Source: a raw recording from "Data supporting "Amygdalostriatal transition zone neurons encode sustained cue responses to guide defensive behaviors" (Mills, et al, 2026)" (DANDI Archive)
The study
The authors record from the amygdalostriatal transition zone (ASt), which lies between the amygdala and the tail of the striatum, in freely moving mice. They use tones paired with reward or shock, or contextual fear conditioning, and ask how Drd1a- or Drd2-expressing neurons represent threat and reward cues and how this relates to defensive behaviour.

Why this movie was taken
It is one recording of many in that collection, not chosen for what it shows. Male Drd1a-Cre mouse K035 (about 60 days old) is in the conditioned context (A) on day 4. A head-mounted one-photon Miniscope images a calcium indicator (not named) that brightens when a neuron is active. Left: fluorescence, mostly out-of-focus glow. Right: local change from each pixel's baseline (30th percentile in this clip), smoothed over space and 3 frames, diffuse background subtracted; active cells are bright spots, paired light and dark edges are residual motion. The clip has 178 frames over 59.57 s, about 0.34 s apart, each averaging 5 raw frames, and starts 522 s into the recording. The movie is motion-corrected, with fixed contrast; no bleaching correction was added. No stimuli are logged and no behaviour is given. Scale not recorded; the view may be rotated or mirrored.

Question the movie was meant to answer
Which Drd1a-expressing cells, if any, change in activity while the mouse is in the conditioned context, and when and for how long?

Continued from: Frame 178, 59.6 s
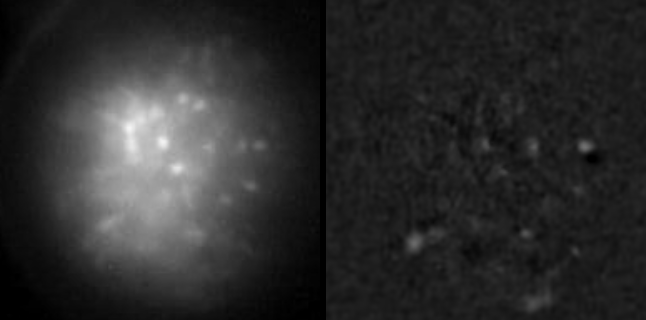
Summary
Drd1a-expressing neurons, probably mostly medium spiny-type cells, rest hyperpolarised and fire when convergent excitation is strong enough. Spikes open calcium channels; calcium then rises within about 1–1.5 s in most cells and clears over seconds. Activity here was sparse, mostly staggered, and came largely from the same cells firing again. A lower-cluster soma already raised at 0 s fired at about 5, 21 and 53 s; the central cell, also raised at 0 s, fired again only near 50 s. One outer-edge cell gave about nine brief rises between 4 and 45 s, while its immediate neighbour fired once, at 46–47 s. The cell in the brightest tissue had two strong transients, from about 21 and 34 s, each peaking within about 1.5 s and then decaying slowly. An upper-edge cell rose slowly from about 6.5 to 12 s. Onsets were more grouped near 32–33 s in the lower cluster and at 41–44 s across separate sites. By 59.6 s most cells were recovering.

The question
The movie answers it partly. Individual cells clearly change activity, usually with rapid onsets; the calcium signal halves in about 1–3 s in most cells and 5–7 s in the slowest. The clearest evidence is at 5.4, 13.5, 21.2–22.5, 35.0, 45.1–47.5, 49.8 and 53.2 s, where compact somata brighten in both views. Spike timing is less certain, because calcium outlasts firing, smoothing blurs onsets and saturation makes strong transients look like plateaus. Tissue motion, at most about a tenth of a soma, makes edge pairs, notably near 11 and 42 s, but is too small to explain the branched signals that lit up then. A cell active through most of the clip would be absorbed into its baseline. Without behaviour, stimuli or this animal in a neutral context, no event can be linked to freezing, threat or the conditioned context; a different mouse in an unconditioned context also shows repeated, staggered transients in a comparable clip.

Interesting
1. Cells differ greatly in how often they fire: two touching outer-edge cells gave about nine rises and one. Different inputs or excitability could explain this. The difference is clear in this minute; its cause is a guess. Unsaturated traces over the whole recording, then slice recordings with input mapping, would test it.

2. Seven of 17 measured sites had onsets within about 2 s near 42 s, more than expected when each site's onsets are shifted at random (p about 0.05); the group near 33 s is within chance. Confidence is low: it coincides with the largest tissue shift, and out-of-focus light can create false correlations between striatal cells [PMC11057506]. Movement could drive both, since D1 neurons in the nearby ventral tail striatum respond when movement starts after freezing [PMC9897731]. Traces aligned to head motion and behaviour would test this.

3. The same branched pattern lit up at 13, 44 and 55.5 s: an elongated body with thin processes that cross the cell in the brightest tissue. The body stayed silent during that cell's own two bursts. This is probably one separate neuron and its dendrites, seen even through a one-photon lens. Confidence is moderate to good for a recurring structure, lower for its identity and for whether spikes or local synaptic input drive it. Two-photon imaging of sparsely labelled cells with a static second fluorophore would settle it.

